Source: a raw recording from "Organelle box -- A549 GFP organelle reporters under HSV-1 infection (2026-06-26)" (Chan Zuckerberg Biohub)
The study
Live human lung adenocarcinoma cells (A549), each well carrying one GFP-tagged organelle marker, are left uninfected or given mCherry-tagged herpes simplex virus 1 (HSV-1) at MOI 3 and filmed on a spinning-disk confocal. For this marker there are 32 infected fields (wells B1, C1) and 9 uninfected fields (well A1); fields of one well may overlap and are not independent replicates.

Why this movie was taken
It is one infected field from a collection recording organelles during infection; it was not chosen for what it shows. Top left: GFP-tagged NPM1, a nucleolus marker, as a maximum projection that may not span the cells' whole depth. Top right: label-free phase, one plane. Bottom left: the virus's mCherry, a signal that fills infected cells, one plane. Bottom right: Hoechst (DNA), one plane. Seven frames, at 0, 3, 6, 9, 12, 15 and 18 h after virus was added; cells can move, divide or detach unseen between frames. Scale 0.352 µm per pixel. Fluorescence is reduced in size and shown at gamma 0.7 with fixed contrast; the brightest parts can saturate. Bleaching, drift and focus are uncorrected.

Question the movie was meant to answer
Do the NPM1 signal, DNA stain, viral mCherry and cell shape change over 18 h after virus is added, and if so when and in which cells?

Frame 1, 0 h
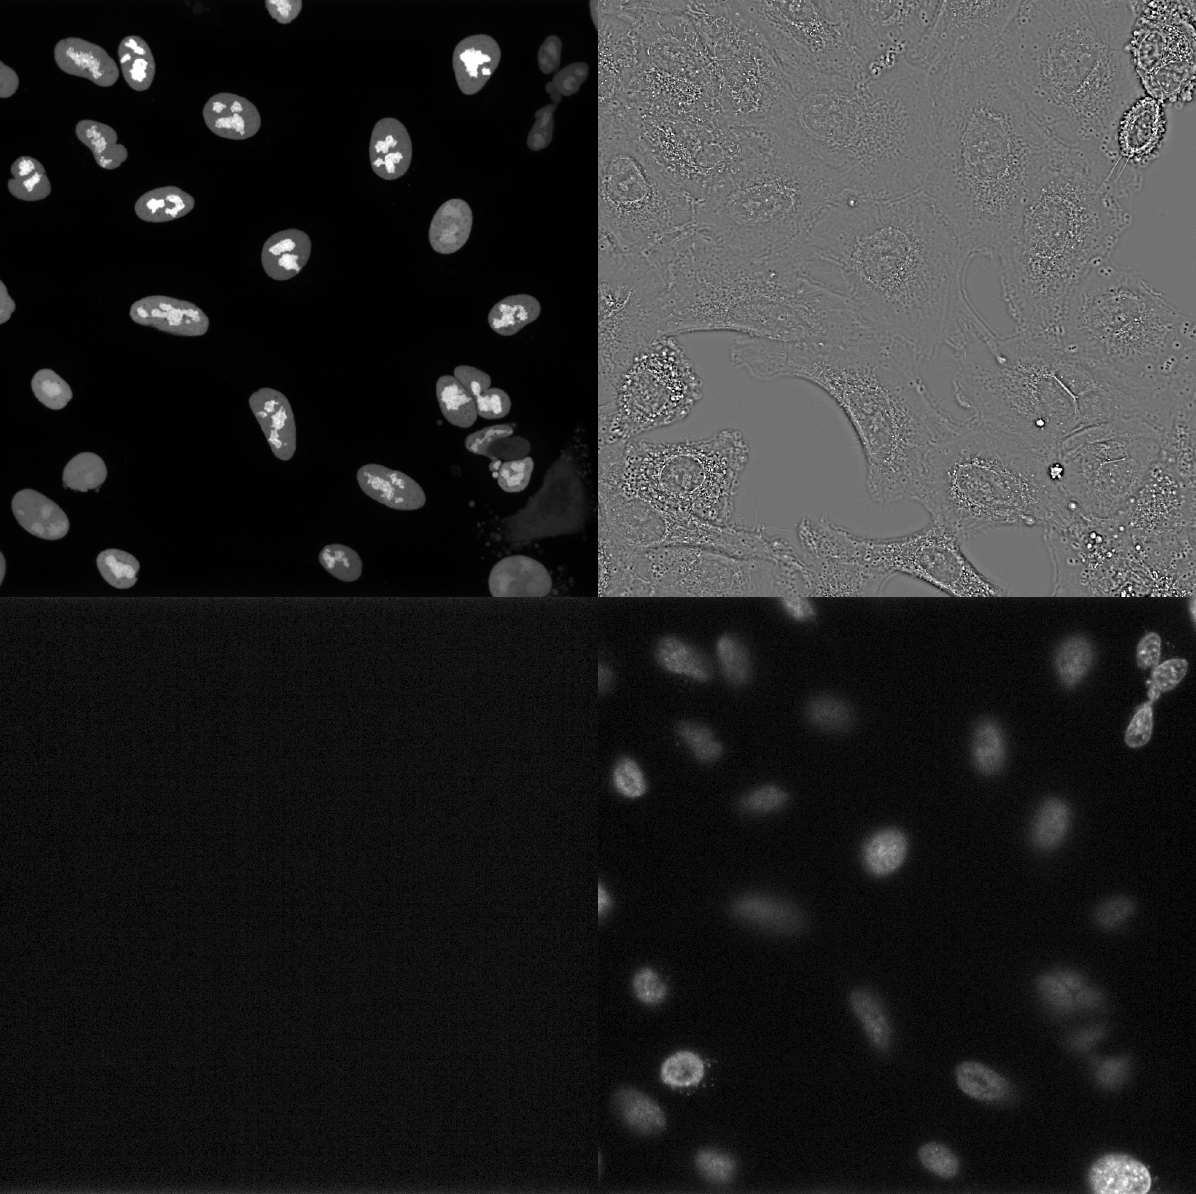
These A549 cells are still running their nucleoli as ribosome factories, before any viral protein can be detected. NPM1 normally concentrates in the nucleolus's outer granular component, where its pentamers bind ribosomal RNA and proteins and help hold together a liquid-like compartment in which ribosomal subunits are assembled. It also exchanges with a dilute nucleoplasmic pool. Most nuclei show both pools, with bright, lobed nucleoli in a dimmer nucleoplasm.

HSV-1 must deliver its genome into these nuclei, transcribe it with host RNA polymerase II and replicate it there. In other work, its replication compartments push host chromatin aside and nucleolar proteins are redistributed, so NPM1 and Hoechst can report on that takeover. The virus's mCherry is at background in every cell, as expected before viral gene expression; this does not show which cells have taken up virus.

The starting population is already mixed. A few nuclei, including several near the lower edge, have largely diffuse NPM1 with weak nucleoli, and one tight group has lobed or fragmented nuclei. With no time for infection to act, these probably reflect differences in cell cycle, stress or reporter level, and should not later be credited to the virus. Most cells are flat and spread, with a few compact, granular ones.

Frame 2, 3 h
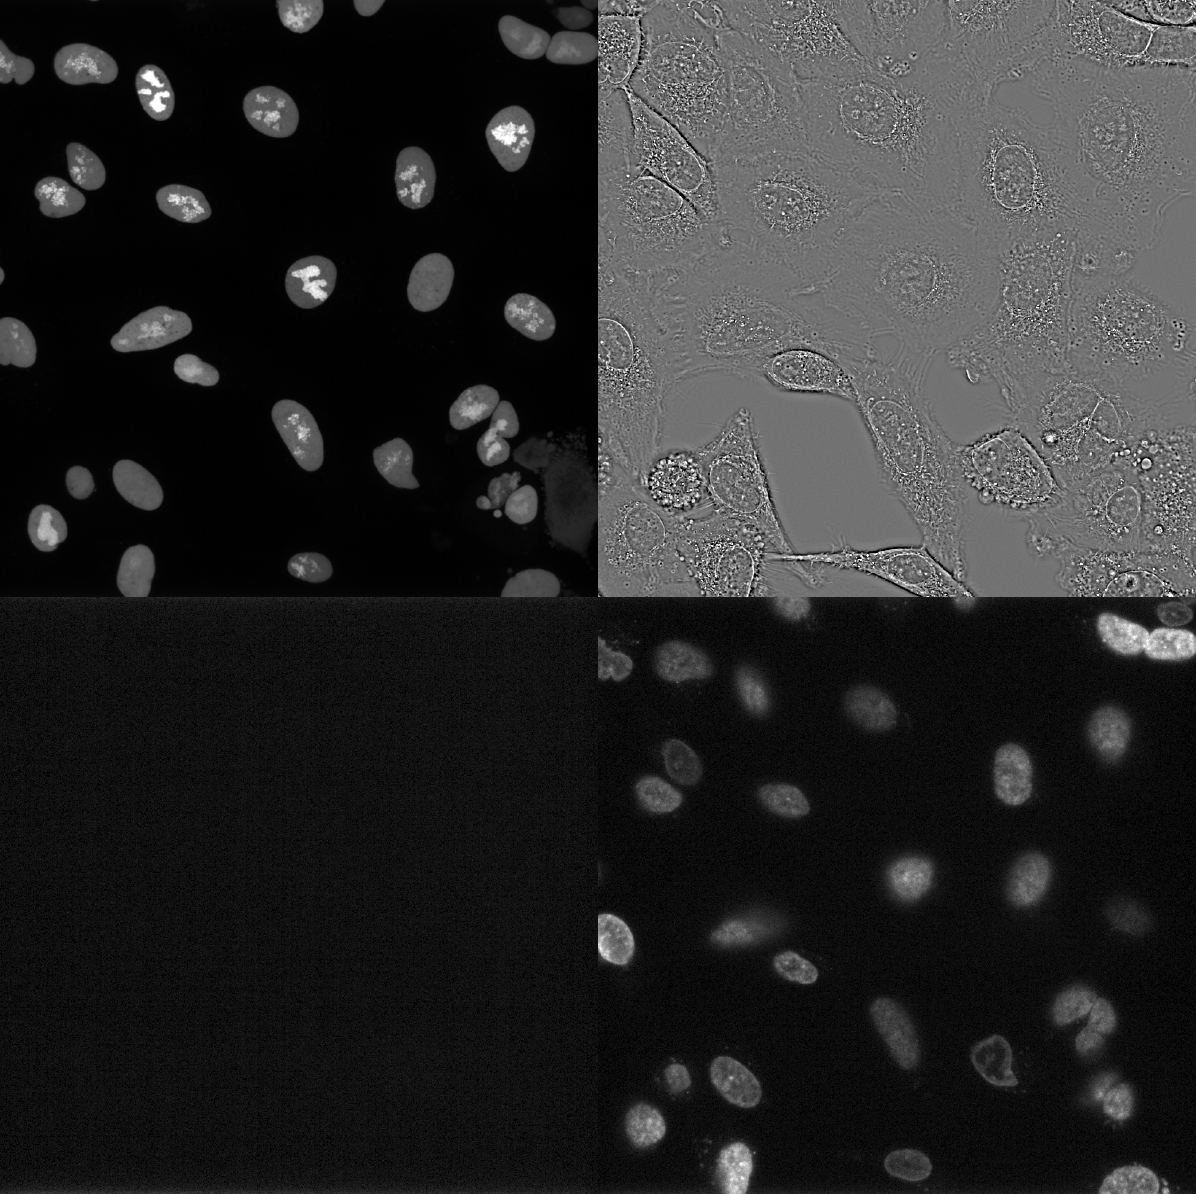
Nucleoli are loosening in many cells before any viral mCherry rises above background. Where NPM1 had formed bright, smooth-edged lobes, it now lies in smaller, dimmer granular clusters with less contrast against the nucleoplasm. Among bright nucleoli that can be followed from 0 h, contrast has fallen by about a quarter. One nucleus right of centre with only faint nucleoli at the start is now nearly uniform. The response is uneven, as a central cell and a few others keep bright nucleoli.

Bleaching or routine stress from imaging is an unlikely cause. Over the same three hours, nucleoli in uninfected fields lose only about 5% of their contrast; a fall of more than a fifth occurs in 8 of 11 followed nuclei here and 2 of 35 there. NPM1 is therefore probably leaving a granular component disturbed by early infection, below mCherry detection. In other work the viral protein UL24 is enough to disperse NPM1 (B23) from nucleoli (PMC3019417), but nothing here identifies the viral factor.

In the lower-right half, one cell has apparently retracted from a spread shape, with a kinked nucleus, weak nucleoli and Hoechst mostly at the rim. This may be early chromatin displacement, but Hoechst focus has changed and a rim-stained nucleus was already present at 0 h.

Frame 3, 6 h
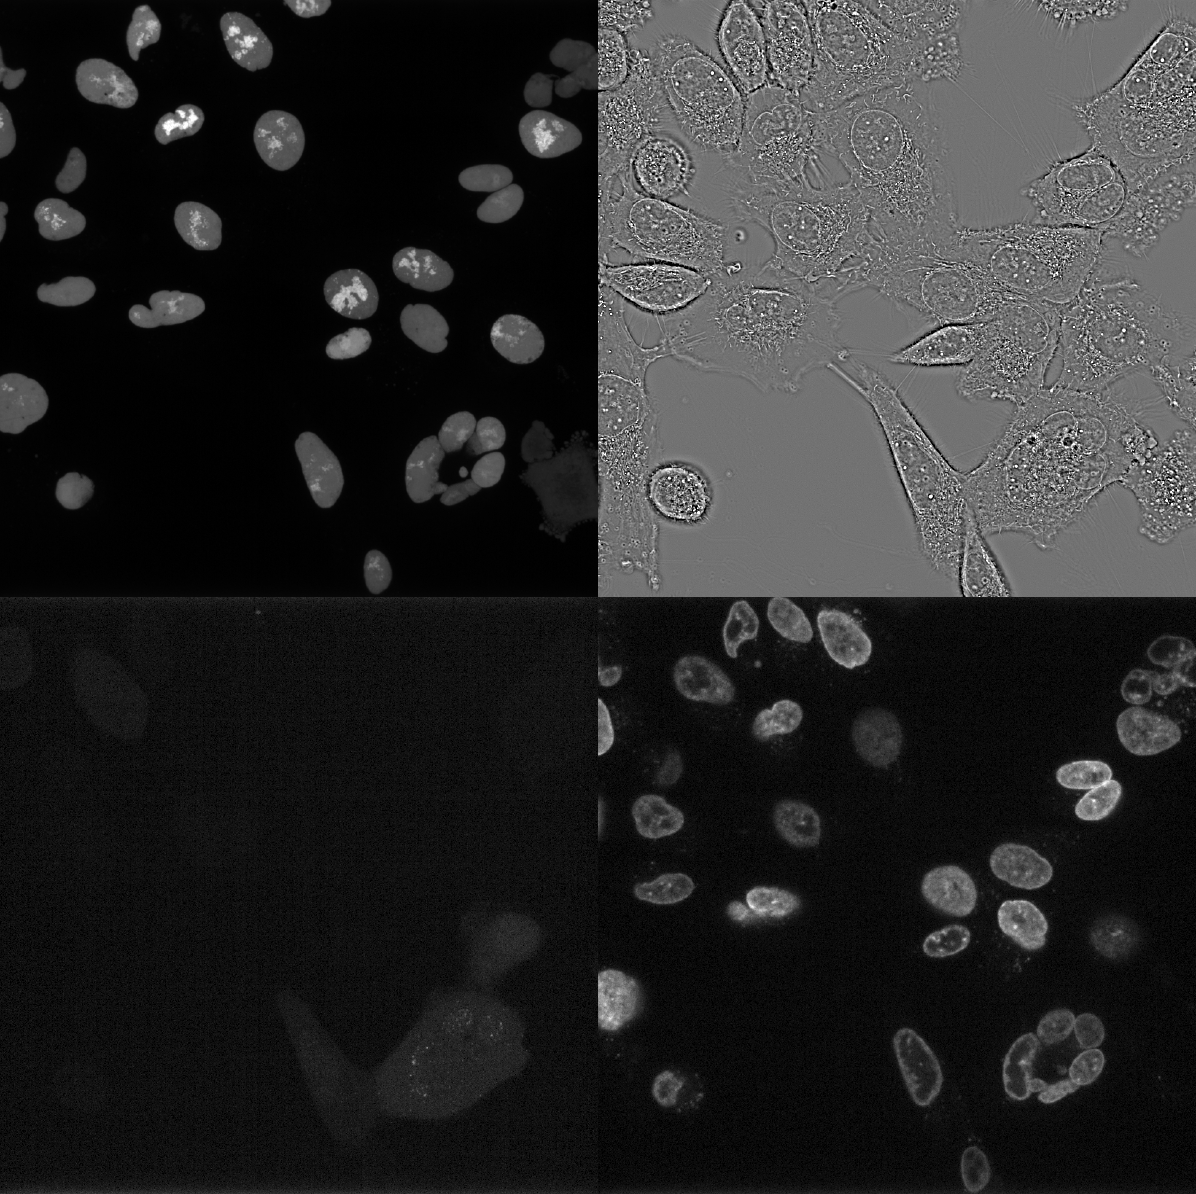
Viral gene expression has now become detectable in a few cells, and nucleolar disassembly continues. mCherry rises faintly through an elongated lower-central cell, a large multinucleate cell beside it, and the cell above; an upper-left cell is barely above background. In the multinucleate cell the mCherry also forms small puncta lying within the nuclear outlines, so some of the tagged protein may already be gathering at nuclear viral assemblies.

The elongated cell links the changes best: its NPM1 clusters have faded to small remnants in an evenly labelled nucleoplasm, while Hoechst has shifted from filling the nucleus to its rim. Growing viral replication compartments are probably pushing chromatin outward, although sharper Hoechst focus may exaggerate this. Several nuclei in the multinucleate cell look similar. Clustered nuclei were present from the start, so virus-driven fusion cannot be inferred.

Neither nuclear change tracks mCherry closely. Some nuclei without detectable mCherry are nearly NPM1-uniform, and a small spindle-shaped cell near the centre has rim-weighted chromatin while mCherry-dark, perhaps from infection below detection or pre-existing differences. The central cell keeps bright nucleoli, though these are more broken up.

Many cells have retracted and gaps have widened, probably through weakening adhesion, but migration may contribute.

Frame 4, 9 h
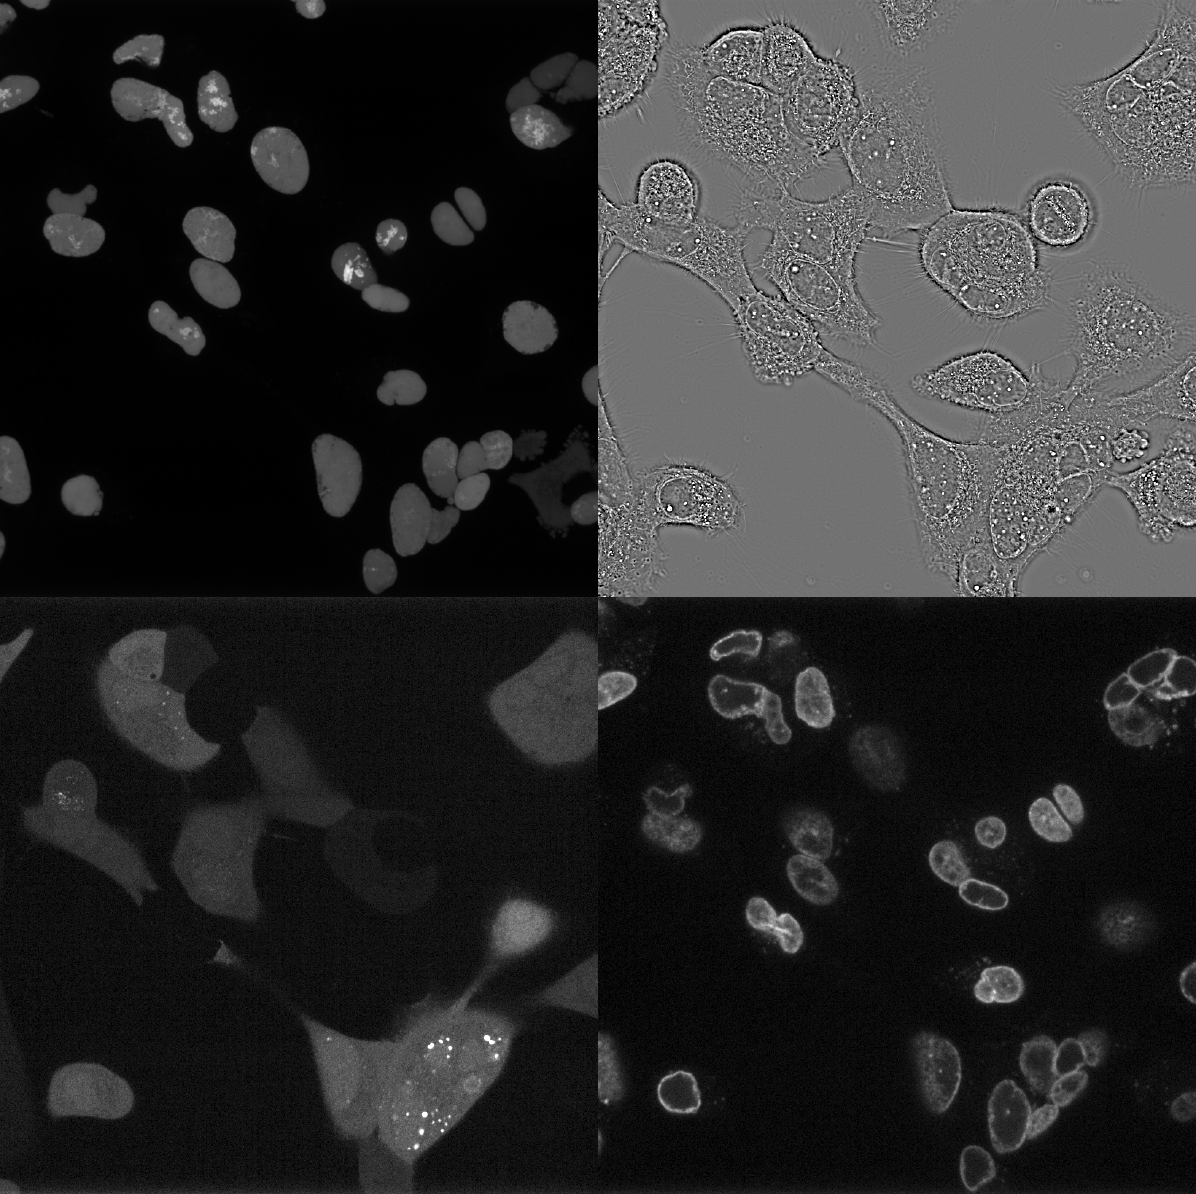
Viral gene expression has now spread to most cells, and the nuclear takeover is far more advanced. The mCherry fills many cells that were dark at 6 h, so that about 60% of nuclei now lie in cells clearly above background, probably reflecting uneven entry or progression as well as possible new spread.

In the mCherry-positive lower-left cell, the upper-right cluster and parts of the multinucleate cell, Hoechst outlines hollow nuclei and NPM1 is nearly uniform. Expanding replication compartments probably press chromatin against the envelope while nucleoli lose their ability to hold NPM1. The large upper-central nucleus has lost most NPM1 clusters as its cell became mCherry-positive, whereas a dark compact cell beside the upper-left infected cell keeps both clusters and filled chromatin.

The link remains imperfect in both directions. The paired nuclei in a rounded cell right of centre are NPM1-uniform but mCherry-dark, with chromatin still filled, while a barely mCherry-positive central cell already holds one strongly hollow nucleus beside another with bright NPM1 clusters. Neither NPM1 dispersal nor hollowing can therefore be read off reporter level, perhaps because mCherry accumulates later than the nuclear changes.

The multinucleate cell's mCherry puncta have grown and brightened within its nuclear outlines. That position favours viral assemblies in or on the nuclei over cytoplasmic vesicles, although one plane cannot place them in depth.

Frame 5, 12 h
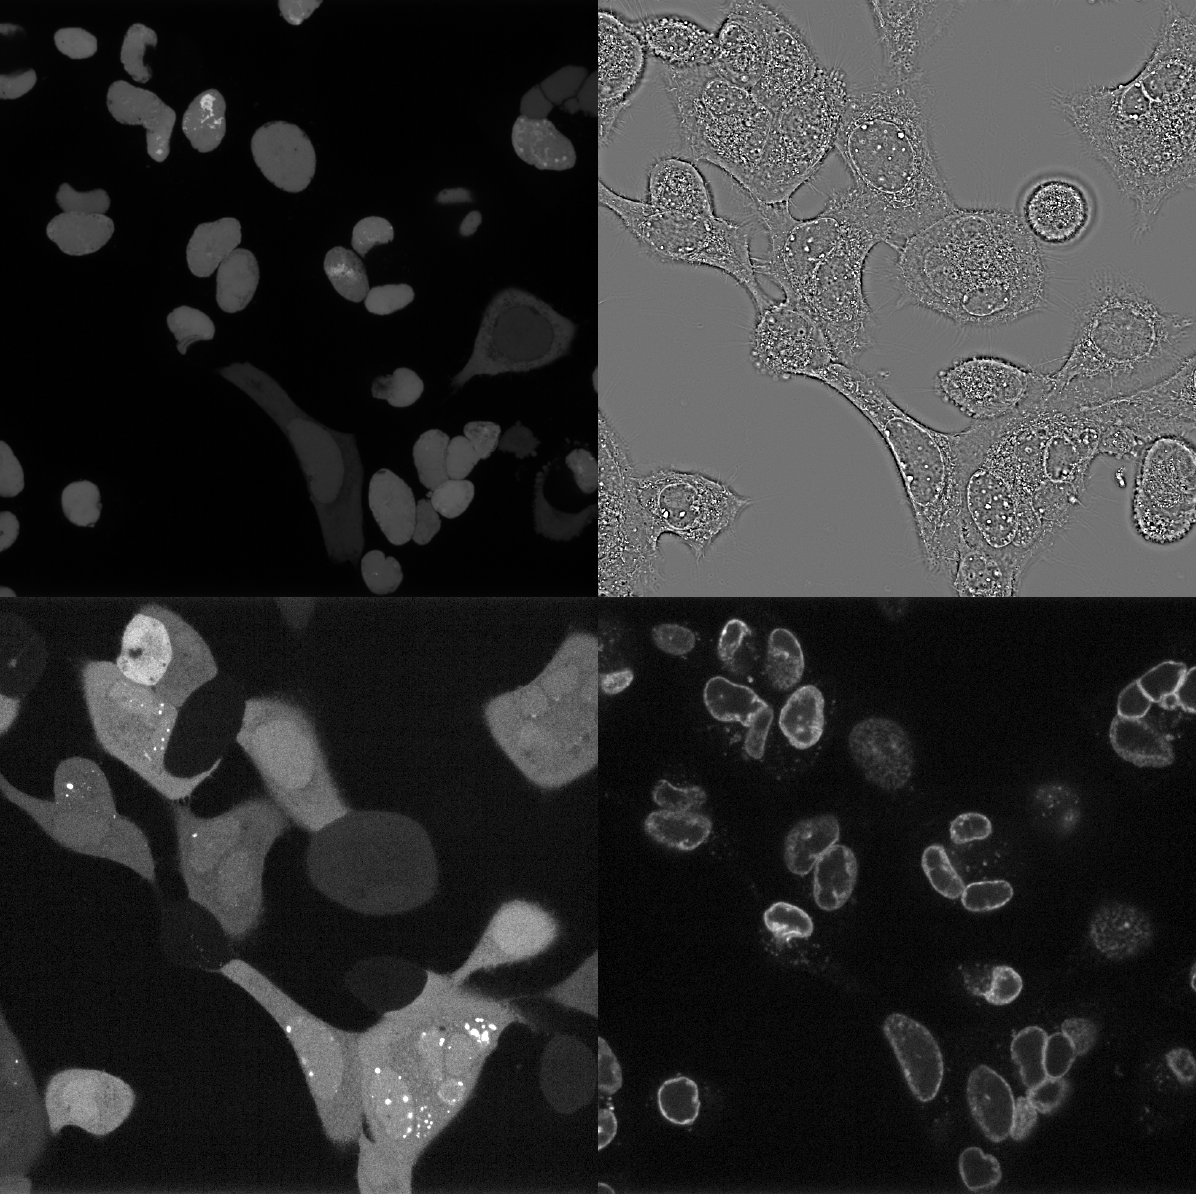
Nuclear containment of NPM1 is now failing in some infected cells, a step beyond nucleolar dispersal. In the tailed cell at right, the cytoplasm has filled with NPM1 while the nucleus has become darker than it; the elongated lower-central cell also gains cytoplasmic NPM1, with the nucleus still about twice as bright. The tailed cell's summed NPM1 stays within about 6% of its 9 h value, so redistribution fits better than bleaching. Altered nuclear transport or a leaky envelope could explain it; in HSV-1-infected Vero cells, nuclear pores dilate by 12 to 16 h (PMC6584977). Hoechst still outlines the elongated cell's nucleus. The multinucleate cell retains nuclear NPM1 despite strong mCherry, so viral protein level alone does not set the timing.

At the centre, neighbouring cells have probably fused. At 9 h a faintly mCherry-positive cell curved around an mCherry-dark rounded one; now a single evenly mCherry-filled cell holds three nuclei, with no internal border. HSV-1 glycoproteins can drive such fusion, though the cells' overlap could hide a border. In this cell the bright nucleoli have largely dispersed and the nuclei have hollowed, yet mCherry remains faint. The compact upper-left cell also gains rim-weighted chromatin while nearly mCherry-dark, its NPM1 gathered into one main cluster. Nuclear remodelling can therefore precede strong reporter expression.

Elsewhere mCherry intensifies, with more puncta in the multinucleate cell, consistent with continuing viral protein production.

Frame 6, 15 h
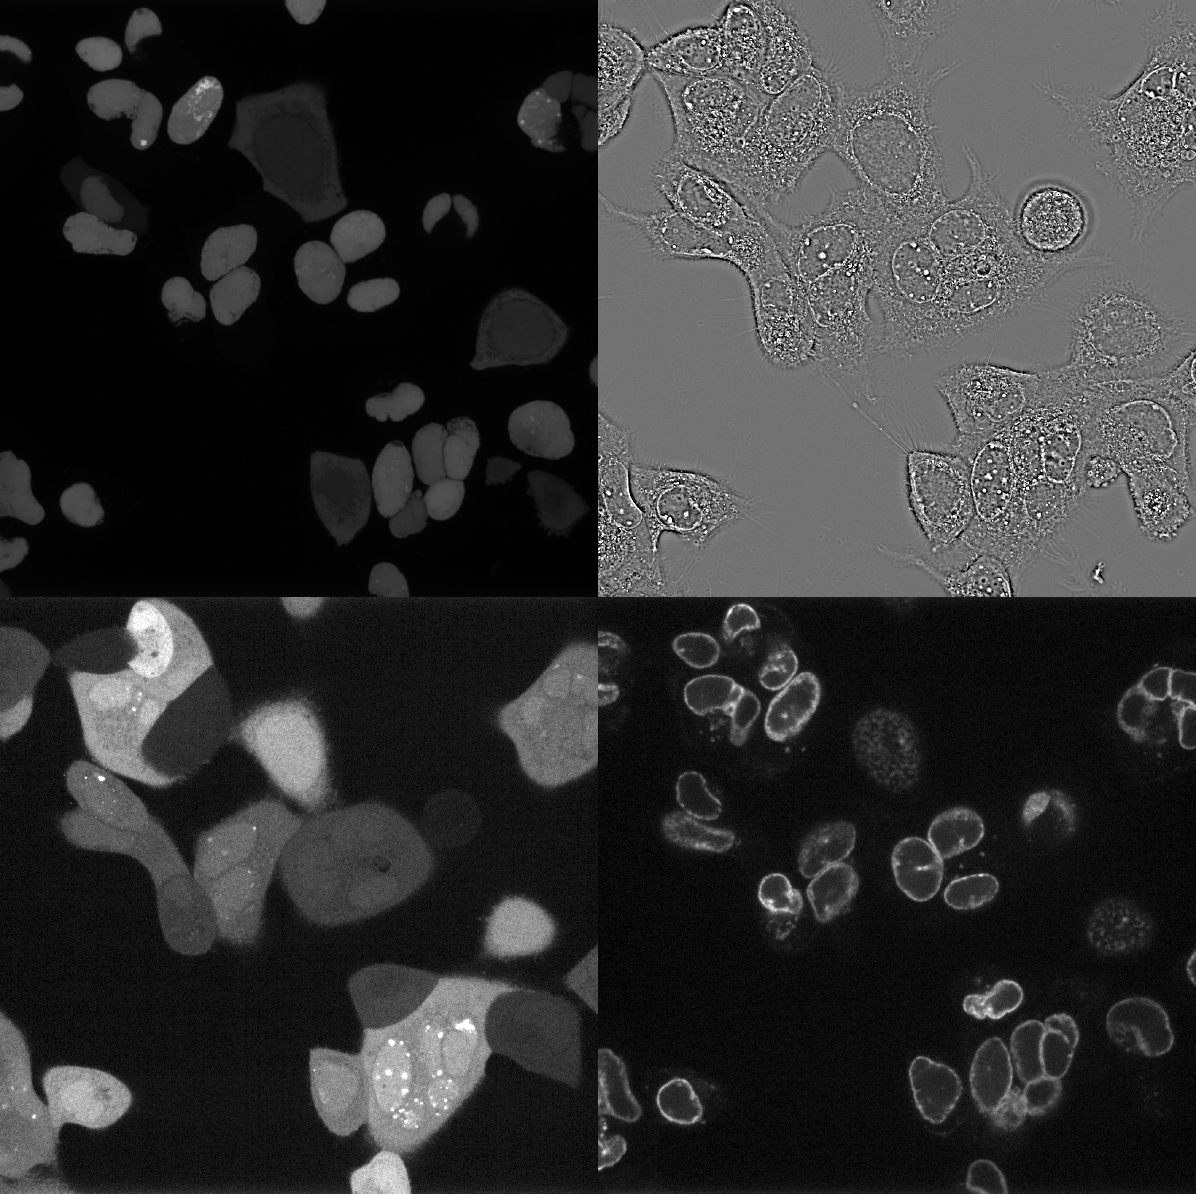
Nuclear NPM1 retention is failing in more infected cells, while their nuclei stay in place. The large upper-central nucleus, evenly NPM1-filled at 12 h, is now darker than its cytoplasm, as in the right-hand tailed cell. That cell's summed NPM1 falls only about 6%, so its NPM1 has mostly moved rather than been lost or bleached. Both cells have speckled, rimless Hoechst, already present at 12 h; the single plane may be grazing chromatin at the nuclear surface, so this is not evidence of a separate chromatin state.

The elongated cell has pulled in its tail, probably losing adhesion, and its NPM1 is now weaker in the nucleus than in the cytoplasm, although Hoechst still outlines the nucleus. Release therefore does not require gross nuclear collapse. One left-hand cell also gains cytoplasmic NPM1, with the nucleus still brighter.

Infected neighbours in the upper-left cluster have probably fused: the mCherry step separating the large cell from the one above it at 12 h has disappeared. The compact cell and a brighter rounded cell beside them keep sharp borders, so fusion is selective.

Slower cells are catching up. The central cell has lost its last bright nucleolar cluster as mCherry rises, two compact cells gain faint mCherry, and the compact upper-left cell becomes faintly positive while keeping NPM1 clusters. The multinucleate cell retains nuclear NPM1 despite brightening puncta.

